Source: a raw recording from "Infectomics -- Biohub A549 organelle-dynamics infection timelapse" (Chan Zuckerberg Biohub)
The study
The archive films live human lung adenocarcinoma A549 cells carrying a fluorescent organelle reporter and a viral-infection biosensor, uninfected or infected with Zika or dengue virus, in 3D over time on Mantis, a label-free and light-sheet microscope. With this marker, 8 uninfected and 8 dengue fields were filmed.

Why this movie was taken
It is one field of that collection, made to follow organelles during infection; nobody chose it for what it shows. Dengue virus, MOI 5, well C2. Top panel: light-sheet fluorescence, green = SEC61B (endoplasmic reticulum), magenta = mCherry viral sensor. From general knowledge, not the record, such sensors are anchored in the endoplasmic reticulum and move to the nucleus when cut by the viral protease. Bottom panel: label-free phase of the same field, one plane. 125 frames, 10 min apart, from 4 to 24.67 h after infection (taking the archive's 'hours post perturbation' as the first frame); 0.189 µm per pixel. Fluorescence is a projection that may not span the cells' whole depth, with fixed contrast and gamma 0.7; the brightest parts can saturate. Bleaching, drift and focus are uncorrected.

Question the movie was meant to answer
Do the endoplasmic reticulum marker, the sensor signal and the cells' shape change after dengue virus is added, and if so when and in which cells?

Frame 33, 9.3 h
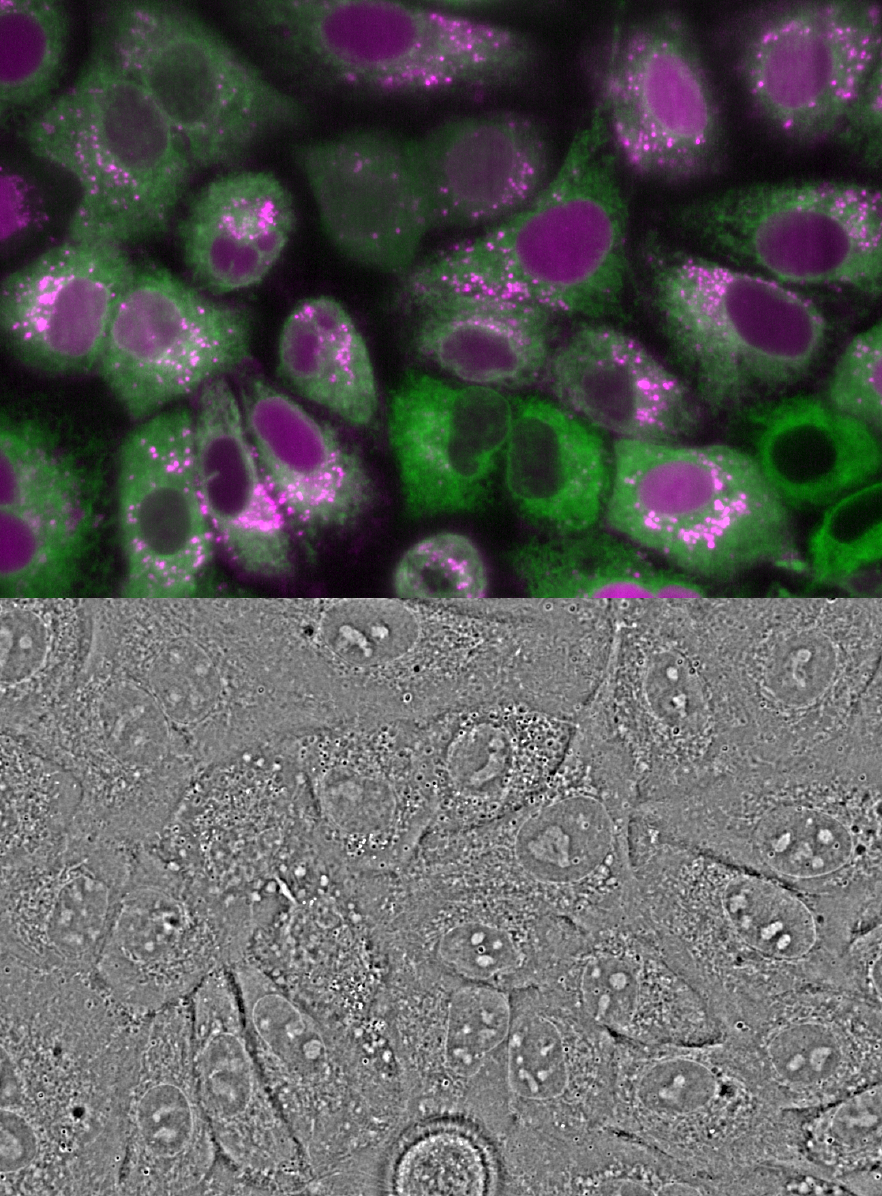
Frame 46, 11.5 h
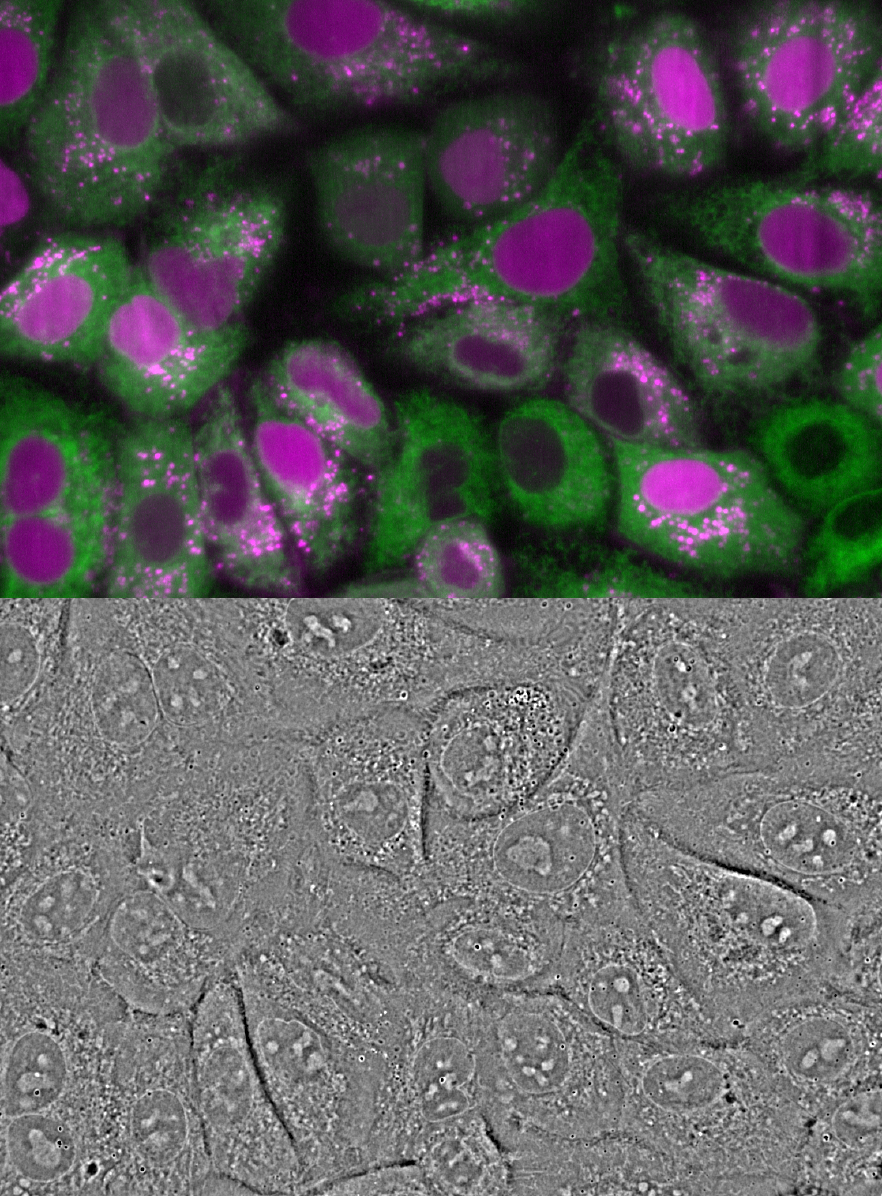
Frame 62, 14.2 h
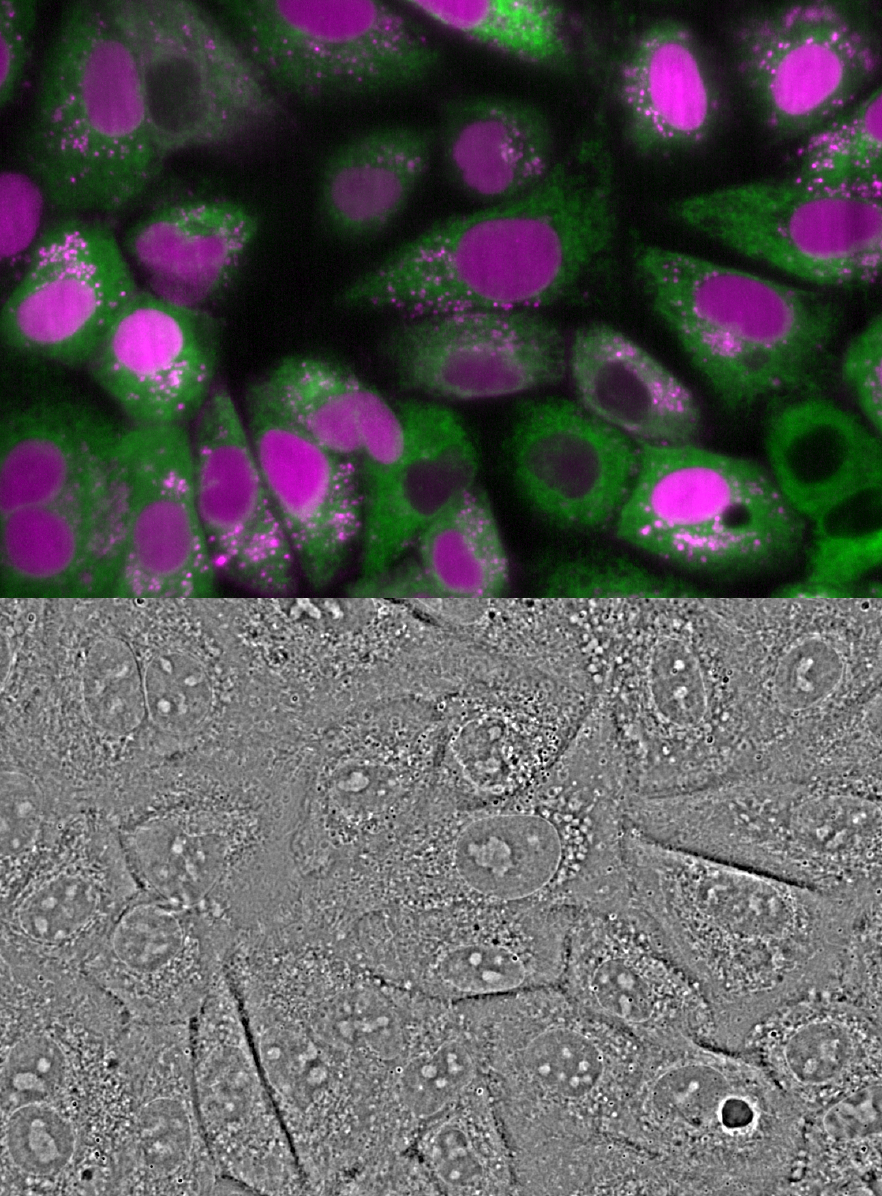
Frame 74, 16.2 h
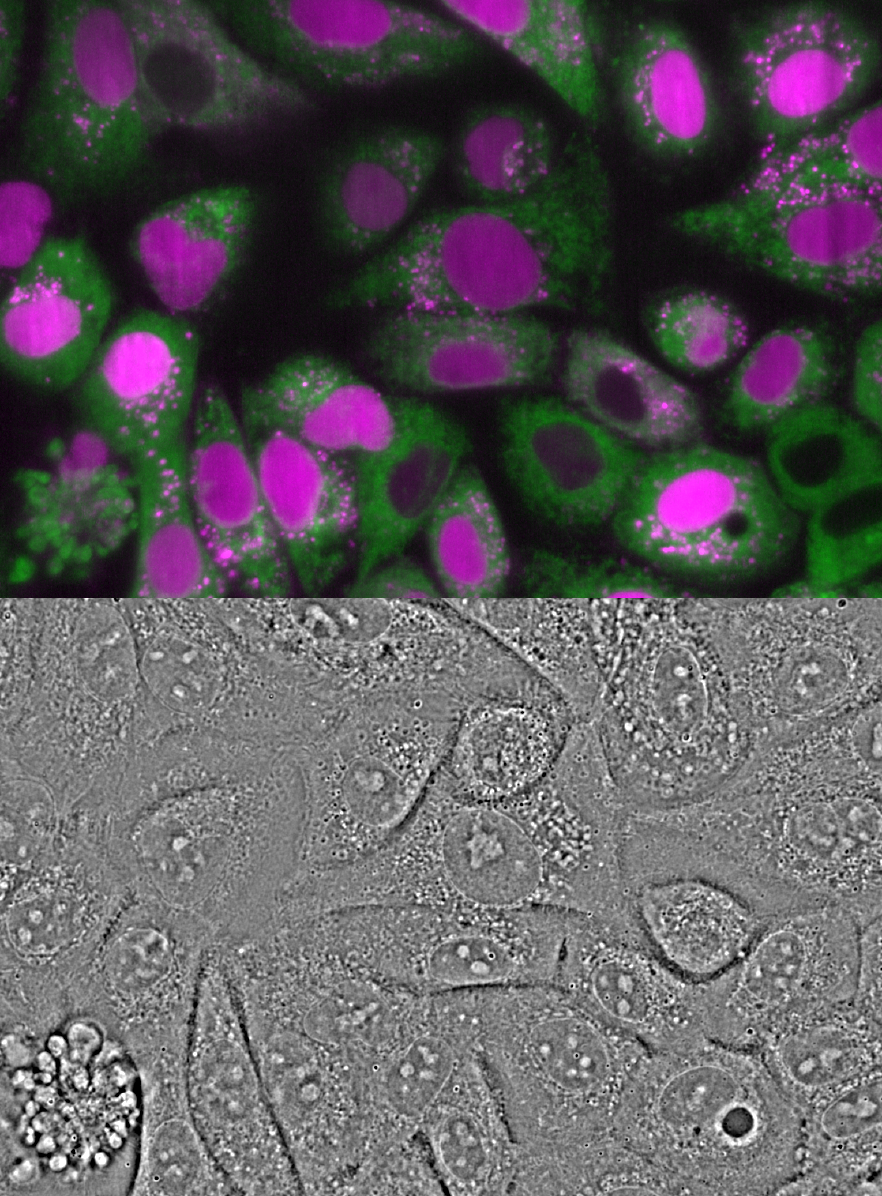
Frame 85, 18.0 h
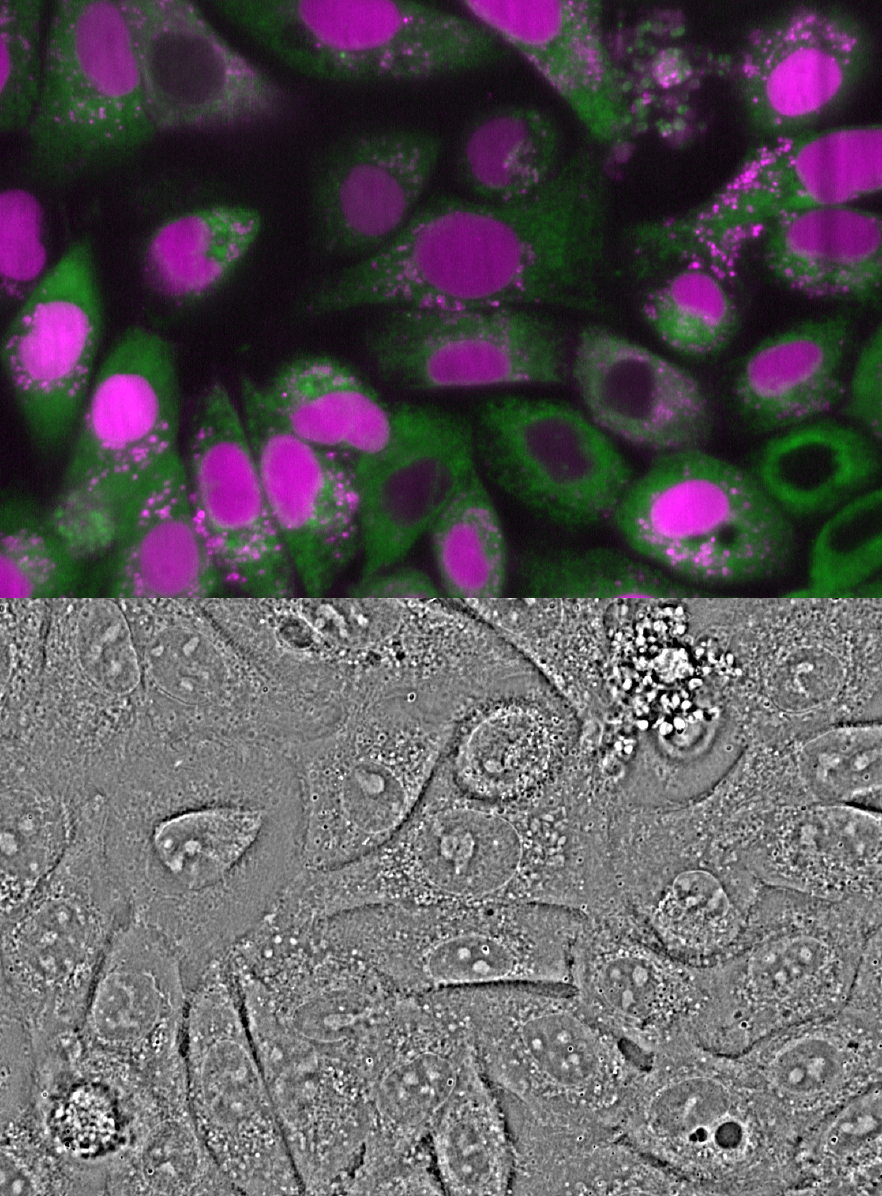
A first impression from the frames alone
Responders seem to lose ER-associated sensor as their nuclei fill, while dark-nucleus cells keep it. Seen: at 4-6 h most cells near the 4 h sisters have cytoplasm carrying both SEC61B and diffuse sensor. By about 14 h responder cytoplasm is almost pure SEC61B outside the puncta. The dark-nucleus sister and the dark upper-left cell keep a mixed cytoplasm to late times, including the last frames for the sister. Inference: this is the reciprocal loss of an ER-anchored precursor expected from proteolytic release. It would argue against rising expression or focus as the cause of nuclear gain and would mark dark cells as holding intact substrate. The notes followed nuclei and puncta but not this diffuse pool.

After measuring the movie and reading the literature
Infection sensor leaves cytoplasm as nuclei fill
In 21 of 21 tracked cells from one dengue-treated well whose nuclei filled with the infection sensor, the sensor faded from the rest of the cell relative to an endoplasmic reticulum marker, while three treated cells with dark nuclei and 14 of 15 uninfected cells did not show this.

What cannot be tested comes first: the archive has no protease-dead sensor, inhibitor, viral stain or z-stack, so cleavage by dengue protease, the infection state of dark cells and a mass balance are untested.

The sensor starts in two pools: bright puncta, and a smooth pool that follows SEC61B, including the nuclear rim. The claim is that the smooth pool empties as the nucleus fills. With one fixed rule that keeps clear of nuclear glow and puncta, the ratio of diffuse mCherry to SEC61B fell in 11 of 11 tracked converters in the main movie and 10 of 10 in C2_000000 (same well). It rose in 3 of 3 dark-nucleus cells that carry sensor, and fell in only 1 of 15 uninfected cells. The two ranges barely separate: the highest converter is 0.84-fold and the lowest control 0.85-fold.

Whole fields agree. SEC61B fades nearly identically everywhere, yet the ratio at 17.3 h is 0.46 and 0.42 in dengue against 0.85 and 0.96 in uninfected fields. The dengue ratio climbs again after 19 h, when many cells are dying.

The clearest case is the pair of sisters from the 4 h division. Until 13 h both hold ratios of about 0.7-1. Then one falls to about 0.4 by 21-22 h while its nucleus rises from 0.14 to 0.46; the other stays at 0.72-1.01 with a dimming nucleus. Crops show the rim and reticular sensor leaving one cell and staying in its sister. A late converter in C2_000000 shows the same switch by eye.

Some measurements went the other way. My first ring, close to the nucleus, gave rising ratios in W, Q, Y, V and P, contaminated at least in W, Q and Y by glow; the corrected rule was written after that failure. A slope measure was flat in the converting sister, and a texture measure failed outright. The dark sister's sensor also dims in absolute terms, so it is kept only relative to SEC61B. One dark-nucleus cell has little sensor at all.

A partial-depth projection could hide sensor when cells change shape, but SEC61B passes through the same projection and was not lost in parallel. Release from the ER with redistribution remains the best reading; extra turnover of anchored sensor may contribute.

This is how the sensor class is built to behave. FlavER (PMC9640912) already reports dengue-protease release from the ER with the ER marker left behind. What remains is a per-cell check of the emptying pool: useful for telling true responders from sensor-poor cells, but not new biology.

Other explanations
1. Bleaching, drift or focus as sole cause (about 2%): SEC61B fades alike in all fields, and dark and uninfected cells do not lose R/G. Bleaching does explain part of the absolute fall.
2. Rising SEC61B (about 2% as sole cause): mCherry itself fell in 21 of 21 converters; may contribute in the C2_000000 late converter, whose green brightens after 20 h.
3. Higher expression or leakage into the nucleus without precursor loss (about 3%): predicts no cytoplasmic loss.
4. Turnover of anchored sensor or translational shut-off alongside release: about 20-25% as a contributor, not exclusive with the main reading; cannot alone give nuclear gain.
5. Projection or measurement: a partial-depth projection could drop sensor if cells round or flatten, but SEC61B passes through the same projection. Nuclear glow adds apparent cytoplasmic red, so it works against the finding. The archive's projection excludes any absolute balance. Gamma was undone; averaging over frames or excerpting is not involved.

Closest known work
Nearest opened: PMC9640912 (FlavER; passages read). Same: ER-anchored NLS reporter cut by dengue protease, separate ER marker stays; live imaging 4-24 h, onset about 8 h, half-maximum about 14 h; no nuclear gain in mock; dead protease gives no translocation. Differs: U2OS cells, GFP-NLS reporter with KDEL marker; in the passages read the plot is nuclear reporter/ER ratio, not the puncta-free cytoplasmic pool. The Fig. 7A,B caption suggests merged panels that may show the loss (figure not seen).
PMC5850402 (passages read): A549, Zika NS4B-NS5 GFP-NLS reporter, ER localisation, cleavage-site mutant, nuclear:total GFP. Differs: Zika, and reported insensitive to dengue protease.
PMC5697845, PMC7600424, PMC11203561 (search entries only, not opened): related release-from-ER or nuclear-relocation sensors.
What is left as new: only per-cell measurement of the emptying pool against SEC61B in this dataset; no new biology.

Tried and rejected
Measurements against the reading: (a) the first near-nucleus ring gave R/G rising in W (0.47 to 0.71), Q (0.70 to 1.10), Y (0.77 to 0.87), V (0.46 to 0.52) and P (0.53 to 0.58), and roughly flat in M and J; a check also had J rising late (to about 0.95), X erratic and C2_000000 cell C rising (0.41 to 0.63). I had set W, Q and Y aside after seeing this, so I reran everything with one rule avoiding glow: W 0.53, Q 0.53, Y 0.66, J 0.66, X 0.27, C2_000000 cell C (there 'a') 0.38. The second rule was devised after the first failed, which is a caution. (b) Cell Fg rose 0.43 to 0.61 while its nucleus only began to fill (0.09 to 0.18 at 12 h); it could not be followed and is not in the 21. (c) Red-on-green slope fell in T, L, V, M but was flat in the converting sister P (0.53 to 0.51). (d) A high-pass texture slope was mostly negative even in dark cells, so it failed as a test. (e) One uninfected cell fell to 0.85, and in a check some uninfected cells were flat or falling (0.54 to 0.38), without nuclear gain. (f) The nucleus-versus-R/G correlation is negative in dark cells too, so it is not evidence. (g) Hand-placed centres slip in some control and C2_000000 frames (for example B3_001001 d at frame 20), giving false nuclear values. Converters were chosen by hand for nuclear filling and trackability.

